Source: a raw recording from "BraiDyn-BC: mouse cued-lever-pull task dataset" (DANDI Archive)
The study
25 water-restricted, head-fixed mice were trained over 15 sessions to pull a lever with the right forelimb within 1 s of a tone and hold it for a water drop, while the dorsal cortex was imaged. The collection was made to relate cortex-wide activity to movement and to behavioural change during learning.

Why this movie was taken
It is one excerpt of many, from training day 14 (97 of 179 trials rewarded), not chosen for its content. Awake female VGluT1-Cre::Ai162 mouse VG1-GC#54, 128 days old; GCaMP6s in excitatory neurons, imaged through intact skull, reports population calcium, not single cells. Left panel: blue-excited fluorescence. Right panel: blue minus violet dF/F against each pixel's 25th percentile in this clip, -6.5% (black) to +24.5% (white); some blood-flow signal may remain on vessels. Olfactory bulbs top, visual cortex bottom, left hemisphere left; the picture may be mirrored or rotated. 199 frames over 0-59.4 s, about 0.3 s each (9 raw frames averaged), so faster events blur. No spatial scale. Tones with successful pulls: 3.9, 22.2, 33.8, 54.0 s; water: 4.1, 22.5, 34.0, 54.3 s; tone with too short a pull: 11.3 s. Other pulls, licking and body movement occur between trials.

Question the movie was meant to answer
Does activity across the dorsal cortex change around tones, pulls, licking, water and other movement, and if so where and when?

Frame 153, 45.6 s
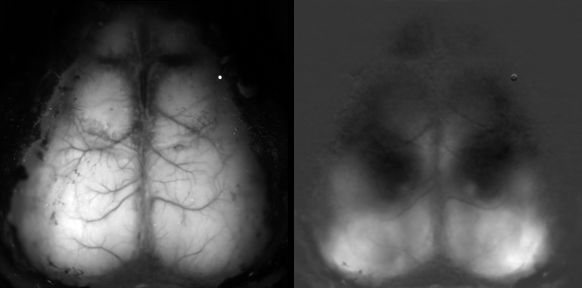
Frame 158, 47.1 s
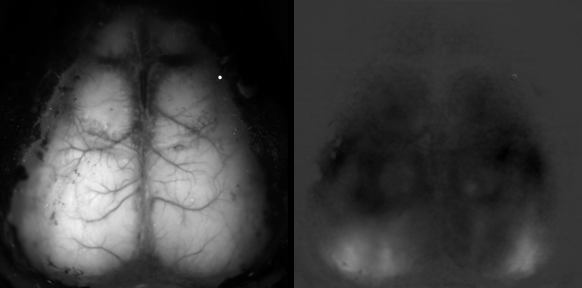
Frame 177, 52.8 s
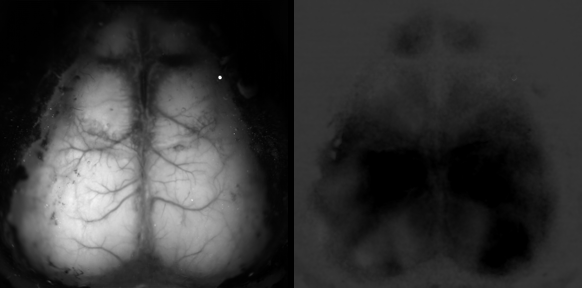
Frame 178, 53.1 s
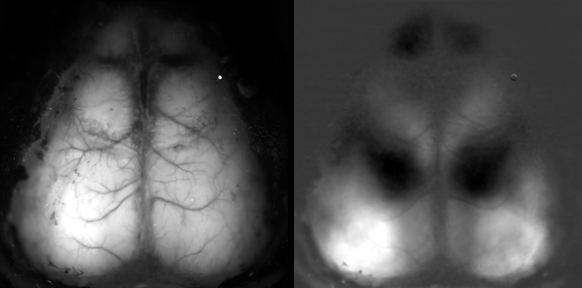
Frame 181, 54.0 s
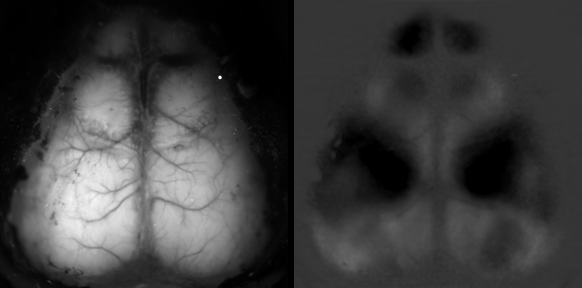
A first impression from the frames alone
Two visual bursts are immediately preceded by deep visual dips, as in an off-on rebound or an eye closing and reopening. Seen: visual cortex lies far below reference at 44.1-45.0 s and is intensely active at 45.6 s. Right visual cortex is far below reference at 52.5-52.8 s and strongly active one frame later at 53.1 s. The notes treat the dips mainly as possible blood signal and the bursts separately. Inference: dip and burst may be one biphasic event. A blink or eye closure would remove visual drive and reopening would restore it in both hemispheres. A synchronous quiet period followed by rebound, as in drowsiness, could also do this, fitting the low load. Blood volume could deepen the dip but should not reverse in one 0.3 s step. The 21.9 s burst has no comparable visual dip just before it, so this would not explain every burst.

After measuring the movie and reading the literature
Visual bursts after quiet spells: link unproven
In a mouse working in the dark, two sharp bursts in visual cortex did follow very quiet moments, but in this recording only 4 of 10 bursts did so, about what nearby moments give by chance, so a linked off-then-on event is not shown and eye closing and reopening is unlikely.

What could not be tested comes first: there is no eyelid or pupil trace, no electrode and no 30 Hz data here, so no cause is tested. In this movie the statistical link came out null.

The two events themselves are real, 2 of 2. Visual cortex on both sides sat at about -3 to -5% until 45.0 s, then rose to +13 and +17% at 45.6 s. At 52.5-52.8 s left and then right fell to nearly -6%, and one frame later stood at +22 and +16%. Both survive with no violet subtraction, so blood correction did not make them. Averaging to 0.3 s cannot make a 1.2 s dip, though it hides faster cycles. The clip's reference, each pixel's 25th percentile, partly makes the negative sign: all six clips have a similar floor. Silence and active suppression cannot be told apart.

The two dips differ. The first is local while somatosensory cortex is above reference; the second includes somatosensory cortex, with the hemispheres one frame apart.

Is the dip tied to the burst? Here 4 of 10 bursts follow a bottom-decile dip; nearby moments give 3.2 to 3.7 (p=0.41-0.55), and 5 of 9 dips lead to no burst. Over six movies and four mice it is 22 of 54 against about 17 (p=0.07-0.12). Several results go against my reading: simple surrogates (p<0.01), shifted bursts (p=0.02) and decay-aware surrogates at 0.3 and 0.6 s (p=0.003, 0.023) all favour some excess, as do the deepest dips, 17 of 54 against about 10. A weak general tendency, or clustering of dips and bursts in the same variable state, would both do this. Visual variability is higher when somatosensory cortex is low (5.82 against 2.64), which favours clustering but does not prove it.

Eye closure is unlikely, not excluded. Tasks and imaging were in darkness with excitation shielded, so lids would remove little visual drive. Yet a 910 nm LED was adjusted to set pupil size, so some light may have been usable. The human blink dip and overshoot needs a visible image and is brief.

I commit to ordinary fluctuation at 65%, rebound at 23%. The nearest opened paper describes bursts alternating with silent periods, also in awake rest. What is left is two events in one animal, so interest is low. The source passages read do not describe them.

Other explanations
1) True off-on rebound (synchronised, drowsy-like): about 23%. For: the pooled excesses above, flat 1.2 s dip, low load from 44 s. Against: 4 of 10 against 3.7 here, no local-null p below 0.06, 37 of 60 dips with no burst, hemispheres one frame apart at 52.5-52.8 s. Needed tests, not possible here: electrode in visual cortex, 30 Hz data, whole session.

2) Non-visual saccade or eye-movement input: about 6%. For: V1 responds to saccades with retinas silenced, with suppression below baseline for non-preferred directions (PMC9534749). Against: tens of milliseconds, not 1.2 s. Needed: eye position; exists in the dataset, not available here.

3) Eyelid closing and reopening: about 4%. Against: tasks and imaging were in darkness with excitation shielded from the eyes; dip 1 lasts 1.2 s while human blinks occlude the pupil 100-150 ms; a right-only burst at 51.9 s (8.9 against -1.1). For, or at least not excluded: the paper says a 910 nm LED in front of the mouse was adjusted in brightness to set pupil dilation, so the eye may have received some usable light; light leak and a longer closure are possible. Needed: eyelid video.

4) Blood-volume, subtraction or averaging artefact: about 2%. Both survive with no violet subtraction.

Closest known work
Nearest: PMC9722264 (opened in passages). Bursts of activity alternating with silent periods, which can be local and are also reported in awake rest. Same kind of alternation; its data are mainly under anaesthesia, in the passages read. What is left as new: only that a visual-cortex silence and burst appear in two events of one awake mouse in darkness, with a link unproven.

PMC5102580 (opened in passages): human V1/V2 dip on eye closure and overshoot on reopening. Same shape; differs in species, visible image, brief and blink-locked.

PMC12894671 (opened in passages): awake-mouse voltage imaging, spontaneous 5-Hz bouts in V1, and depolarisation-hyperpolarisation cycles in evoked bouts with retrosplenial cortex. 5 Hz is not resolved here.

PMC5883328 (opened in passages): locomotion or arousal gives V1 depolarisation then hyperpolarisation, the reverse order.

PMC9534749 (opened in passages): non-visual saccade signal in V1, tens of ms.

PMC10089924, PMC4686423, PMC12632314 (search openings only, not opened): arousal-linked synchrony and local on/off periods.

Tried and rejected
Blood artefact: rejected by the blue/violet split and gain sweep. Symmetric (IAAFT) surrogates and circular shifts favoured a link when pooled; I do not take them as proof, because slow calcium decay and clustering of variable periods bias them, but decay-aware surrogates at 0.3 and 0.6 s still favour it. Threshold matters: at prominence 10 the shift test gives p=0.12, at 5 p=0.01. Pre against post burst (22 against 14 of 54) is matched by decay-aware surrogates at 0.6-1.0 s (p=0.32-0.54), but over the same mouse's three movies at 0.3 s it is not (p=0.007). Worry that the local null was too strict because nearby times share the dip: leaving those out and widening to 10 s gave p=0.41-0.53 here, p=0.07-0.11 pooled. Dip-to-burst: 23 of 60 against 30% in surrogates, p=0.09 at prominence 7, p=0.04 at 5. Limits: 3-15 bursts per movie, no correction for multiple testing, hand-drawn ROIs, bursts in the last 1.8 s excluded (58.8 s).

